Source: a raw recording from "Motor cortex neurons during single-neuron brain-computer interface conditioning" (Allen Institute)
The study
In a single-neuron brain-computer interface, the activity of one chosen neuron earns the mouse reward. The session also has spontaneous-activity and two-photon photostimulation blocks. Mouse 740369 is a female Slc17a6-IRES-Cre/wt; Ai230/wt.

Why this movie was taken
It is a randomly drawn excerpt of the conditioning block; other windows show the same field during spontaneous activity before and after conditioning. It is single-plane two-photon imaging of primary motor cortex, 155 µm deep. Grey shows green calcium sensors, brighter with activity: injected, cell-body-targeted RiboL1-GCaMP8s, plus XCaMP-G from the mouse line, which also carries the opsin ChRmine. The 200 frames cover 0 to 41.01 s, about 0.21 s each; each averages twelve motion-corrected 58.2 Hz frames, so faster events are blurred. Contrast is fixed across windows (gamma 0.7), so brightness is not linear. Trials 66 to 70 start at 7.4, 14.7, 19.4, 31.4 and 40.6 s. The conditioned neuron and reward times are not given. Times are by frame count; short gaps are possible. The metadata scale, 3.55 µm per pixel, is unverified and probably too large. The experimenter noted water running out from under the objective during the session.

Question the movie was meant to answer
Which cells, if any, change in brightness during conditioning, when, and with what relation to trial starts?

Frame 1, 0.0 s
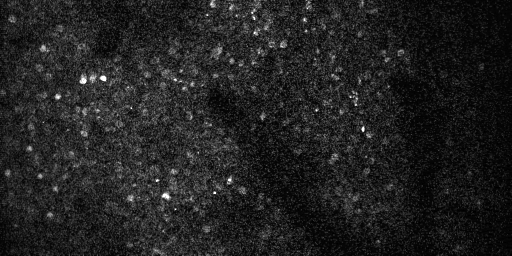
This is a sheet of neurons in upper layer 2/3 of primary motor cortex, probably mostly excitatory cells, since the Cre driver follows the VGLUT2 gene. When such a neuron fires, voltage-gated channels admit calcium, which binds GCaMP8s or XCaMP-G and raises fluorescence; pumps and buffers then clear it over tenths of a second or longer, so each brightening is a smoothed report of spiking. RiboL1 tethers GCaMP8s to ribosomes, concentrating it in the soma, though XCaMP-G may add some neuropil signal. The interface rewards the mouse for one neuron's activity, so the circuit could come to drive that cell, through local recurrent and long-range inputs. This excerpt can show which cells fire around trial starts, but not which one is conditioned.

At 0 s, 7.4 s before trial 66 begins, most visible somata are dim, several of them rings with dark nuclei, as expected of cytoplasmic sensor at low calcium. A few are much brighter, notably a pair of compact cells flanking a dimmer neighbour. One frame cannot separate firing from high expression or unhealthy, sensor-filled cells; only change over time can. The dark oblique band is probably the shadow of an overlying blood vessel, and lost immersion water could also dim the signal, so silence there is uninformative.

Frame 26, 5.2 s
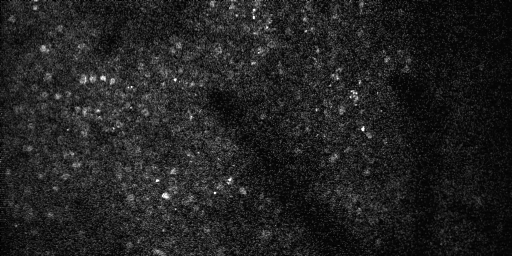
Calcium is probably falling in several neurons after firing that began before the excerpt, with a brief shared rise on the way. The pair member farther from the vessel stays bright to 0.8 s and then declines gradually to little more than half its signal by 2.3 s, a time course compatible with pumps and buffers clearing calcium once spiking stops. So its initial brightness was not simply high expression. Its partner holds its brightness to about 3 s and fades only then, which fits firing that lasted longer. A soma beside the row loses more than half its signal by 2.7 s. The next soma along the row becomes clearer from about 1.4 s and is still visible at 5.2 s, and one soma nearer the vessel, beyond the line of the row, brightens from about 3.7 s, so bouts also start while others end.

At 1.4 to 1.6 s many somata rise together, by about a tenth on average, and subside by 3.5 s. Small bright puncta keep their brightness. In other work a depth change of a few micrometres alters such small structures more than somata [PMC7318612], so weak shared drive is likelier than axial movement, although small shifts are possible. All of this precedes trial 66, so none of it can be a response to that start.

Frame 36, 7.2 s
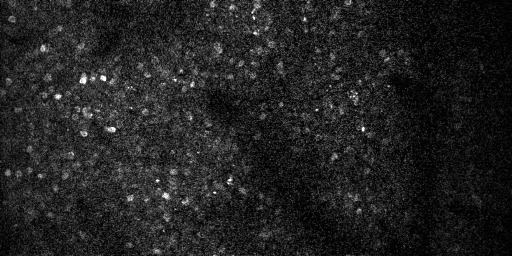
Many neurons across the field probably become more active together just before trial 66, after about 1.5 s of relative quiet. Averaged over several hundred somata, the signal starts to climb at about 6.6 s and is roughly a fifth higher by 7.2 s. The strongest rises are in both members of the pair, a soma beside the row and two positions below it; one of those two is barely visible at 7.0 s and among the brightest signals in the field at 7.2 s. A jump this fast fits calcium entering with spikes, since GCaMP8s rises quickly.

The cells between and beside the pair do not brighten, and one soma nearer the vessel, active since 3.7 s, fades as the others rise, so a change in overall gain or recovered immersion water cannot explain it. Small puncta stay steady, which makes an axial shift a poor explanation for the broad rise, though it may affect single cells.

By frame count the rise begins about 0.8 s before the 7.4 s start, so it is not a response to it. Shared input around movement or arousal, or the end of the previous trial, is one guess.

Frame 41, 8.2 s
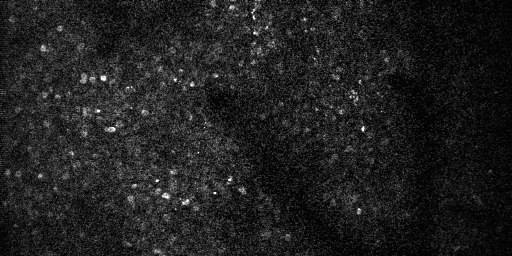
The shared rise peaks around the start of trial 66 and then subsides, while a few cells hold their signal. The member of the pair that faded earlier declines from 7.2 s to a moderate ring by about 8.0 s, and the soma beside the row and the lowest bright soma below it fade alongside. Graded loss over several tenths of a second fits pumps and buffers removing calcium after spiking stops, which strengthens the burst reading for these cells. The other pair member stays bright, and so does the second position below the row, probably through continued firing.

One soma in the lower cluster brightens at 7.2 to 7.4 s and stays bright, a course very like that of the second position below the row, so the two may share input. Another across the vessel shadow brightens abruptly at 7.4 s, within one frame of the start. A compact spot below the row strengthens from 7.4 s while small puncta near it stay steady; it could be an active process or a very local change of focus.

The average over many somata was already rising before the start and falls by more than a tenth between 7.4 and 8.2 s, so the population is more active around the start without clearly being driven by it.

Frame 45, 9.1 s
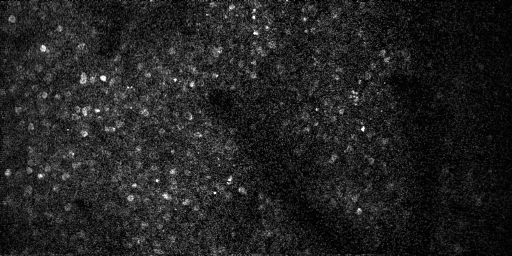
A second shared rise probably begins about 1.2 s into trial 66, while calcium clears from cells that fired around its start. Averaged over many somata, the signal turns upward at 8.5 s and has regained and passed its earlier peak by 9.1 s, as faint rings across the field become clearer. The lowest bright soma below the row, the group just above it and a lower-cluster cell all strengthen from 8.7 to 9.1 s. Small puncta show no matching change, so renewed firing across the population is likelier than a change in depth.

The second position below the row does the opposite: it is still bright at 8.4 s, weaker at 8.7 s and a moderate signal by 8.9 s. The lower-cluster soma that brightened with it before the start fades over the same few frames. Their earlier brightness was therefore not simply a high baseline, and their matching rise and fall again suggest common input. The vessel-side pair member holds its signal, so the cells do not share one time course. A rise this late is not locked to the start itself.

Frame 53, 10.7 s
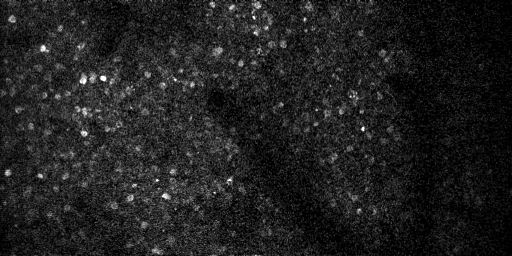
The population is probably in its first sustained active period of the excerpt, with individual neurons firing brief bouts on top. The average over many somata stays high from 9.3 to 10.7 s, and close to a third of the detected somata are above their quiet level, compared with under a tenth before trial 66. Neighbouring tissue brightens a little too, as weak calcium signals from unresolved cells and processes would produce, while small puncta stay steady.

Within this, bouts are staggered. Below the row toward the vessel, a compact signal flares at 9.5 to 9.7 s and is much weaker by 10.1 s, as a short burst followed by calcium clearance would produce. A soma under the lower cluster brightens by 9.7 s, holds to 10.1 s, then dims. Another, near the upper end of the vessel shadow, peaks around 10.1 s, and two ring-shaped somata beyond the row, toward the vessel, emerge at 10.5 s and weaken by 10.7 s.

The fading member of the pair recovers by 10.5 to 10.7 s, suggesting renewed firing, while its partner stays bright. The lowest bright soma below the row keeps its raised signal, which favours sustained firing. The compact spot that appeared at 7.4 s fades between 9.5 and 10.5 s, moving against its neighbours. The raised state comes 2 to 3 s into the trial, so it is not a brief response to the start.

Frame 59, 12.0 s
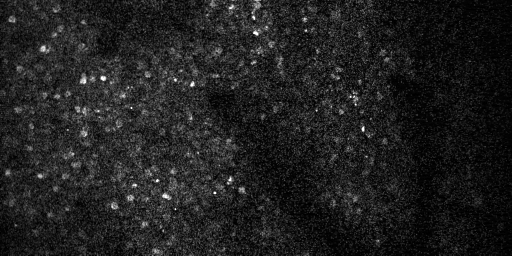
The population's raised activity probably ebbs over this interval, while one neuron starts a long bout of its own. From about 10.9 s rings on both sides of the vessel shadow dim together, and the average over many somata declines by just under a tenth by 12.0 s. Small puncta keep their brightness, so falling calcium in many cells explains this better than a change in depth.

Against that decline, a soma beside the lower cluster is barely visible at 10.5 s, clear by 10.7 to 10.9 s and steadily bright to 12.0 s, as sustained firing would produce. A soma toward the vessel also strengthens from 10.9 s and stays bright. A larger soma above it stays bright to 11.3 s, then fades by 12.0 s, and the lowest bright soma below the row dims at 11.1 s; calcium clearance is the simplest reading for both.

An elongated profile emerges near the top of the field at about 11.1 to 12.0 s. It could be calcium in a process, which XCaMP-G may label, or a structure brought into focus by a small local shift.

These changes come 3.5 to 4.6 s into trial 66, staggered and without evident locking to its start.

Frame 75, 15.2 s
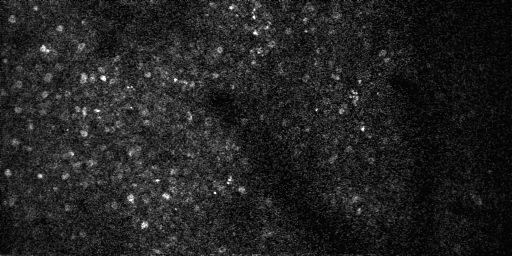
Neurons keep starting and ending bouts at different times as the shared activity declines, and it turns up again at the start of trial 67. The average over many somata recovers briefly at 12.4 to 12.8 s and then falls to 14.0 to 14.6 s. The soma toward the vessel that strengthened by 10.9 s stays bright to about 13.0 s and is weak by 13.6 s, and the soma beside the lower cluster holds to about 13.6 s and fades by 14.6 s, both as calcium clearance after firing would produce. The vessel-side pair member is not constant: it dips at 12.4 to 12.6 s, is bright again by 13.0 s, and declines from 14.2 s to a low near 15.0 s before recovering slightly at 15.2 s.

Trial 67 starts at 14.7 s. The soma under the lower cluster, fairly weak at 14.6 s, doubles its signal by 14.8 s and stays bright to 15.2 s. Other lower-cluster somata strengthen, a faint, broad soma above them emerges, and rings elsewhere become clearer as the average climbs by almost a tenth. Small puncta do not change with them, so new firing across many cells is likelier than refocusing. This rise coincides with the start, but each frame averages about 0.2 s and one trial cannot establish a response.

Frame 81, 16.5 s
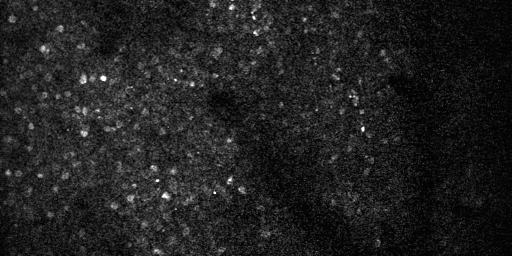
The shared rise around trial 67's start probably reaches its peak about 1.2 s into the trial, with several neurons firing new bouts during it. The average over many somata climbs to 15.9 s, when about a quarter of those detected are above their quiet level, and eases by 16.5 s. The member of the pair farther from the vessel strengthens from 15.7 s to a bright ring at 15.9 s, and the lowest bright soma below the row peaks with it; both ease by 16.5 s. Both had also brightened just before trial 66, so they may share input. The vessel-side member, which was at a low near 15.0 s, recovers to full brightness by 16.1 s, so it too rises after this start.

The soma under the lower cluster that brightened at the start dims to a low level by 16.3 s, and the faint, broad soma above the cluster is lost by about 16.1 s, as calcium clearance after short bouts would produce. Rings that fade over 15.9 to 16.5 s do so as the average falls, while small puncta hold, so waning activity explains them without a change in depth.

The rise follows the start closely here, whereas the rise near trial 66 came before it, so the timing is not fixed.

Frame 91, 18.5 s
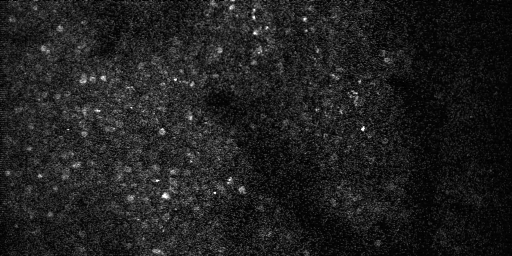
The population probably becomes quiet as trial 67 continues, and the vessel-side pair member clears calcium with it. That cell stays bright to 17.1 s, dims by 17.5 s and is a moderate soma by 18.1 to 18.5 s. Its partner still holds much of its signal at 18.1 s, so defocus or water loss is a poor explanation. High expression alone therefore did not account for its long brightness. The lowest bright soma below the row also fades, to a ring by 17.5 s and a faint one by 18.5 s, which fits the end of its bout, although the two do not decay together.

One neuron does the opposite: a soma between the row and the lower cluster rises from 16.5 to 16.9 s and strengthens to 18.5 s, probably a sustained bout begun about 2 s into trial 67.

Many faint rings are lost by 18.5 s. The average over many somata falls by almost a fifth from 16.3 s and levels off from about 17.5 s, while small puncta remain visible, so reduced firing is the simplest account. All of this precedes trial 68.

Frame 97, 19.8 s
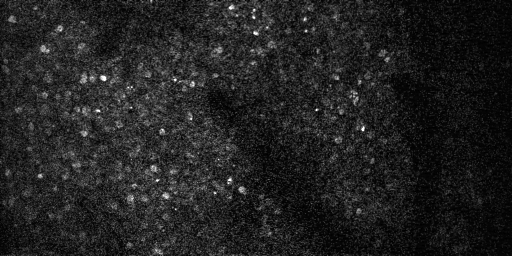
Many neurons probably become more active together around the start of trial 68, with the vessel-side member of the pair the clearest. That cell is only moderately bright from 18.8 to 19.4 s, clearly brighter at 19.6 s, and the brightest soma in the row by 19.8 s, while its partner and the dimmer cell between them change little. A rise largely confined to one of three adjacent somata favours calcium entry over refocusing.

Over the same frames rings on both sides of the vessel shadow become clearer, and the average over many somata, flat until 19.2 s, climbs by more than a tenth by 19.8 s. Small puncta show no matching jump, so this looks like a shared rise in activity. In the lower cluster a ring-shaped soma emerges at 19.8 s and a neighbour strengthens, while the cluster's brightest cell dims, so not every cell joins in.

By frame count the average starts to rise within about 0.2 s of the 19.4 s start. The comparable rise came before the start of trial 66 and at or just after that of trial 67, so the population tends to be active near starts, but the order is inconsistent and coincidence remains possible.

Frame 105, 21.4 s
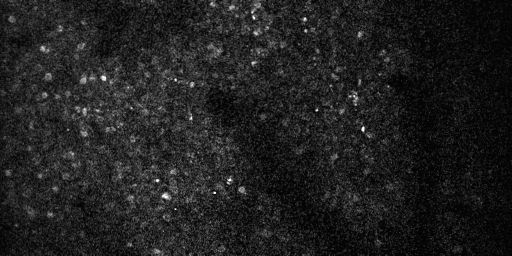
The shared rise around trial 68's start is brief: it holds to about 20.6 s and has mostly ended by 21.2 s. The vessel-side pair member remains the brightest soma in its row, declining slowly from 20.0 s, since its partner stays moderate and the dimmer cell between them weak. Clearance should have dimmed it further by then if spiking had stopped early, so it probably keeps firing through the first 1.5 to 2 s of the trial. The lowest bright soma below the row also strengthens by 20.0 s, stays raised to 21.2 s and is weaker at 21.4 s, probably another short bout.

The soma between the row and the lower cluster that had been raised since about 16.7 s fades stepwise from 19.8 to 20.6 s, just as many others are bright. Graded loss over several frames fits the end of its own bout. A lower-cluster soma fades from 20.8 to 21.4 s, as calcium clearance would produce.

The average over many somata falls by more than a tenth between 20.6 and 21.2 s, which accounts for the rings lost beyond the vessel, and small puncta do not follow it. So activity across the population is raised for about 1.5 s around this start.

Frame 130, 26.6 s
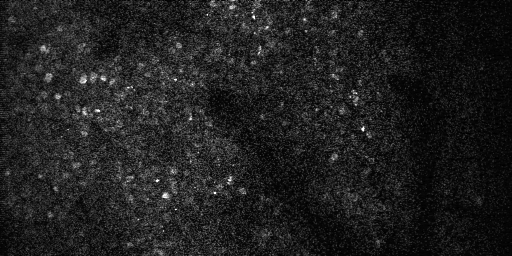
The population is probably in a long quiet period, during which a few neurons fire separate bouts. The average over many somata stays near its lowest level, apart from a small rise around 24 s. The vessel-side member of the pair dims from 21.4 s to a low at 23.1 to 23.3 s, when it merely matches its neighbours, then strengthens to a peak at 24.5 s, probably a shorter bout, and fades again. Its partner brightens with it at about 24.1 s but leads the row by 26.6 s, so the two are sometimes driven together and sometimes not. The cell between them also becomes clearer from 23.9 s.

Midway between the row and the vessel, one soma is weak at 22.3 s, peaks at 23.3 s, is still bright at 23.9 s and is faint by 24.9 s, as a bout of firing followed by clearance would produce. The soma nearer the vessel that was active before trial 66 fires again, with bouts around 23.5 s and from about 25 s, and the soma beside the row rises at 26.0 s.

The compact spot below the row strengthens by 23.5 s while the small puncta beside it stay steady, so it does not by itself show a change in depth. No trial starts here, so these staggered changes show no locking to one.

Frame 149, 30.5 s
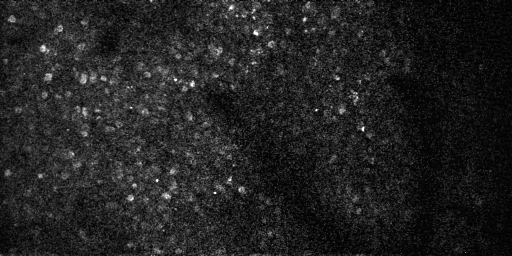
The population's quiet period probably ends here, with activity building gradually across the field in the second or so before 30.5 s. Averaged over many somata, the signal is near its minimum at 29.3 s and about a sixth higher by 30.5 s, as rings across the field become clearer. Near the upper end of the vessel shadow, one soma brightens from about 29.3 s and stands out by 30.5 s, while the compact spot beside it stays fairly steady. That contrast favours calcium entry in the soma over a general gain in signal. A soma at the edge of the lower cluster also grows brighter from 27.8 to 30.5 s.

Other cells end their bouts. The soma beside the row, raised since 26.0 s, fades by 28.6 s. The pair member that had led the row is bright to 28.0 s and dims by about 29.1 s, only partly recovering. The cluster's brightest cell dims between 27.2 and 29.3 s. One soma nearer the vessel falls almost to nothing from 29.7 to 30.5 s just as the average climbs, as it did before trial 66.

Small puncta show no shared change, so I would read the sharpening rings as firing rather than movement. None of this can be a response to trial 69's start at 31.4 s.

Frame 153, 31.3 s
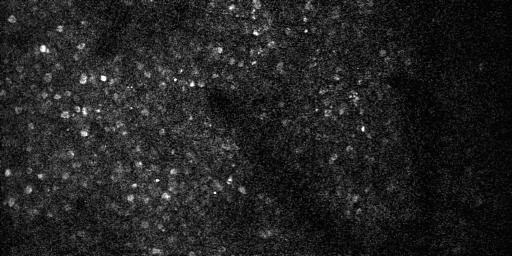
Activity across the population probably reaches a peak just before trial 69, and the pair member nearer the vessel starts a new burst within it. That cell is weak to moderate at 30.5 to 30.7 s, then brightens stepwise from 30.9 s to become the brightest soma in its row by 31.3 s, while the cell between the pair does not follow. Calcium entry explains this better than refocusing. The lowest bright soma below the row rises earlier, by 30.7 s, peaks around 31.1 s and then eases, so the two overlap without rising together. A ring-shaped soma near the group below the row emerges from 30.7 s and is bright by 31.3 s, and one beside the upper end of the vessel shadow stays raised.

Rings toward the far edge of the field also emerge. The average over many somata climbs to a peak at 31.3 s, with nearly a third of them above their quiet level, while small puncta change much less. A depth change could add to single cells but is a poor account of the whole.

The rise precedes the 31.4 s start, as the one before trial 66 did. It could relate to the end of the previous trial, but without reward times this is only a guess.

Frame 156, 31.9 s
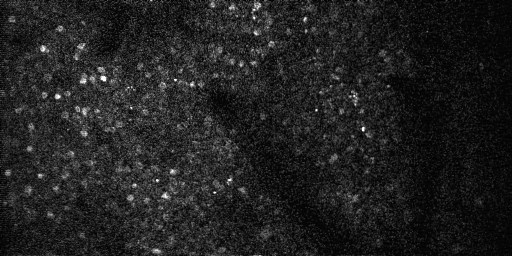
The shared activity probably passes its peak at the start of trial 69 and begins to fall, while one neuron fires strongly. A soma beside the row, beyond the end farther from the vessel, is a modest signal at 31.3 s, doubles by 31.5 s and is the brightest cell in its neighbourhood at 31.7 s, while the somata on either side change little. Such a local rise favours calcium entry. It coincides with the 31.4 s start, but each frame averages about 0.2 s and this is one trial; the same cell also rose just before trial 66, so the order is unclear.

The pair member nearer the vessel stays bright through the start, so its pre-trial bout probably continues or its calcium has yet to clear. Its partner brightens at 31.5 s and dims again by 31.9 s. The lowest bright soma below the row dims steadily, and the ring that emerged near that group before the start fades by 31.7 s, both as clearance after firing would produce. A soma just above the pair emerges by 31.9 s.

The average over many somata falls by about a tenth between 31.3 and 31.9 s, and small puncta do not follow it closely, so the wider dimming is probably the end of a shared rise that had begun before the start.

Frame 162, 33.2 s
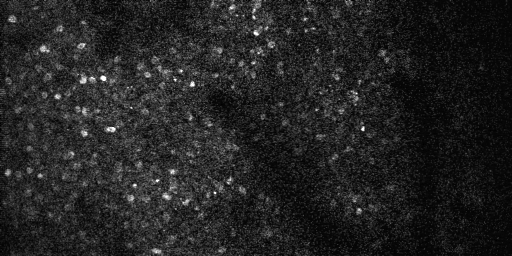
One soma, or two touching ones, below the row probably fires abruptly about 1.8 s into trial 69, as activity across the population rises again. Its position holds only weak signal through 33.0 s, yet by 33.2 s an elongated two-lobed profile there is among the brightest in the field. A jump within one frame fits spike-driven calcium entry reported by GCaMP8s. This is the same position that lit up just before trial 66, and the lower-cluster soma that brightened with it then brightens briefly in this frame too, so the two probably share input. Decay in place would further favour firing.

The average over many somata reaches a low at 32.4 s and climbs by about a sixth by 33.2 s, which can account for the rings that become clearer without a change in depth.

Other cells keep separate time courses. The soma that burst at the trial start fades from 32.2 s, as calcium clearance would produce. One above the lower cluster rises by 32.8 s and dims by 33.2 s, probably a short bout. Near the upper end of the vessel shadow, another strengthens from 32.8 s and stays bright. The vessel-side pair member remains bright throughout, suggesting continued firing.

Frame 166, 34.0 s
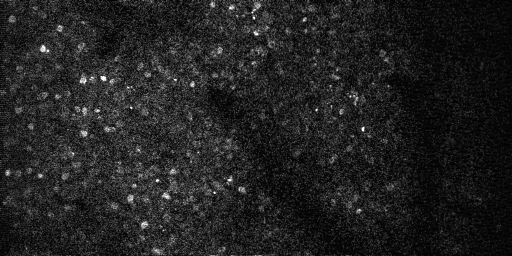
The population is probably near its most active in the excerpt while calcium clears from the two-lobed profile below the row, which now resolves into two touching ring-shaped somata. Their signal falls stepwise from 33.2 s and they remain as weaker rings with dark nuclei by 34.0 s. A graded decay in place over 0.8 s supports the earlier reading of abrupt firing, probably a brief burst. The lower-cluster soma that flashed with them fades as well.

Below the lower cluster, another soma probably starts a bout about 2.2 s into trial 69: it is faint at 33.4 s, bright by 33.6 s and still bright at 34.0 s. A weaker profile just beneath it appears and then fades over the same period. The vessel-side pair member stays bright, so its firing probably continues, and the lowest bright soma below the row is raised too.

The average over many somata peaks at 33.6 s, with nearly a third of them above their quiet level, and eases by 34.0 s. The compact spot below the row returns and the cell between the pair fades, but small puncta elsewhere do not shift together, so these single changes do not establish a change in depth.

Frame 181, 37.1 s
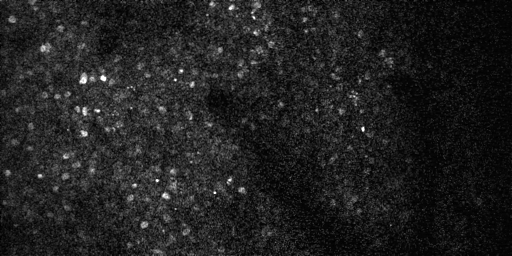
Both members of the pair probably strengthen their firing during this part of trial 69, after a dip. The member nearer the vessel is weaker at 34.6 s than before and recovers to full brightness by about 36.3 s. Its partner is moderate at 34.6 s, strengthens by 36.1 s and rivals it by 36.9 to 37.1 s. The cell between them changes little, which favours calcium entry. The partner's elongated outline suggests that the soma touching it from above contributes. Two somata in the group below also strengthen, one around 35.4 s and the other by 36.3 to 36.9 s, so shared input is possible.

Other bouts are separate. The two touching somata below the row brighten moderately from 35.2 to 35.9 s, probably a second, weaker bout, and fade by 36.1 s. The soma under the lower cluster declines from 34.6 s to a trough near 35.4 s and regains its signal by 36.7 s, as a pause between two bouts would produce. The compact spot below the row weakens and returns over similar times, but it does not track its neighbours elsewhere either.

Averaged over many somata, activity rises again to a peak at 35.0 s and eases by 36.3 s, with small puncta steady. This wave comes about 3.5 s after the trial start, so shared rises are not confined to starts.

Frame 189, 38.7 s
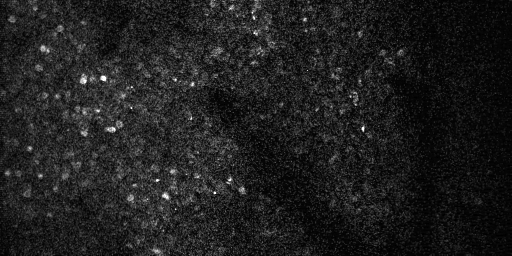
The two touching somata below the row probably fire a new bout about 6.5 s into trial 69. Apart from a brief flicker at 37.5 s they are weak through 37.7 s, bright by 37.9 s and still bright at 38.7 s. Small paired puncta beside them stay visible, so spike-driven calcium entry is likelier than refocusing, and holding the signal for 0.8 s suggests continued firing. The lower-cluster soma that flashed with them at 33.2 s does not join strongly this time, so any shared input is not fixed.

A soma between this profile and the row rises first, by 37.7 s, peaks around 37.9 s and fades gradually to 38.7 s, as a shorter burst followed by calcium clearance would produce. The lowest bright soma in the group dims from 38.3 s, probably ending its own bout, while the vessel-side pair member stays bright.

Below the lower cluster, the soma active since 33.6 s weakens steadily from 37.1 s and is gone by 38.5 s, a gradual loss that fits clearance. Many rings are lost by 38.7 s as well: the average over many somata is raised at 37.7 s and falls by more than a tenth within a second, so the population is becoming quiet. None of this coincides with a trial start.

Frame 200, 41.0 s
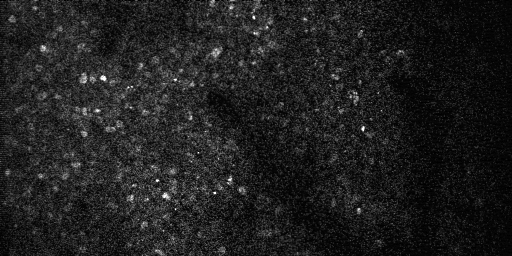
The two touching somata below the row and the ring-shaped soma beside them probably fire further overlapping but separate bouts while most of the population is quiet, then clear their calcium. The ring-shaped soma is bright at 39.0 s and 39.6 s, dips at 40.0 s and is bright again at 40.2 s. The touching pair is weak at 39.0 to 39.2 s and regains its signal by 40.0 s, just as its neighbour dips, though both are bright at 40.2 s. Such independent changes in adjacent cells argue against water loss or a uniform gain change. Both weaken by 41.0 s while the paired puncta stay visible, which fits calcium clearance.

The vessel-side pair member loses about a third of its signal between 39.2 and 40.4 s, then recovers most of it by 41.0 s, a rise that begins just after trial 70 starts at 40.6 s. The other member begins to recover too. Across the vessel, one soma appears by 40.6 s and remains at 41.0 s, as it appeared at the start of trial 66. The average over many somata, at its low at 40.4 s, turns upward by about a tenth, with small puncta steady, so a shared rise is probably beginning again.

Across the excerpt, many cells probably fire in separate bouts on top of shared rises. The vessel-side pair member rises close to every trial start, though sometimes before it and sometimes after.

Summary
When these motor cortex neurons fire, entering calcium binds the sensors; pumps and buffers then clear it, so brightness is a smoothed report of spiking. Over 41 s many neurons across the field probably rose and fell together, with individual bouts on top. Of about 385 detected somata, under a tenth were above their quiet level in lulls and about a fifth to nearly a third during shared rises, which peaked near 7.4, 10, 15.9, 20, 31.3, 33.6, 35 and 37.7 s. Small puncta, which a depth change should alter more than somata [PMC7318612], stayed steady on average, so shared activity explains these waves better than axial movement or lost immersion water. Small local shifts remain possible. Not every cell joined in: one soma nearer the vessel was active in lulls and fell silent before trials 66 and 69. The vessel-side pair member was bright for long periods but dipped near 6.4, 12.6, 15.0, 18.3, 23.3, 28.4, 34.6 and 40.4 s. Its partner followed a partly different course, peaking near 7.2, 10.9, 15.9, 27.2 and 37 s. Two touching somata below the row fired at 7.2, 33.2 and from 37.9 s.

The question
Many cells change, most convincingly the pair, whose members change while near neighbours do not (19.4 to 19.8 s, 30.7 to 31.3 s). Activity across the population rises close to all five trial starts: from about 0.8 s before trial 66, at or just after trials 67, 68 and 70, and over the second before trial 69. The vessel-side pair member also rises near every start, beginning between about 0.8 s before and 0.4 s after. The soma beside the row rises near trials 66 and 69, the soma under the lower cluster at trial 67, and one across the vessel at trials 66 and 70. Shifting the start times along the excerpt rarely gives as strong a shared rise, but this was tested after seeing it, on five starts, and equal rises occur mid-trial. So activity clusters around starts without proof of a response, and the conditioned neuron cannot be identified.

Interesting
1. Shared rises near starts sometimes come first. They could reflect reward, licking or arousal as the previous trial ends; movement signals are strong in motor areas in other work [PMC12779545]. The average swings less in one spontaneous window before and one after conditioning, which fits task engagement but is weak evidence. I am fairly confident the rises are real, less so about the cause. Align all trials to trial ends, rewards, licks and face video, and compare with shuffled times.

2. The vessel-side pair member rises near every start, yet also mid-trial. It could be a task-driven cell or one strongly coupled to the shared state. Confidence is low with five starts. Test whether its activity still predicts trial events after the population average is removed, and compare it with the spontaneous blocks.

3. The touching somata below the row and one lower-cluster soma brightened together at 7.2 and 33.2 s, but not clearly from 37.9 s. Common input would explain this, as could chance. Measure their correlation over the session, then photostimulate one cell while imaging the other.

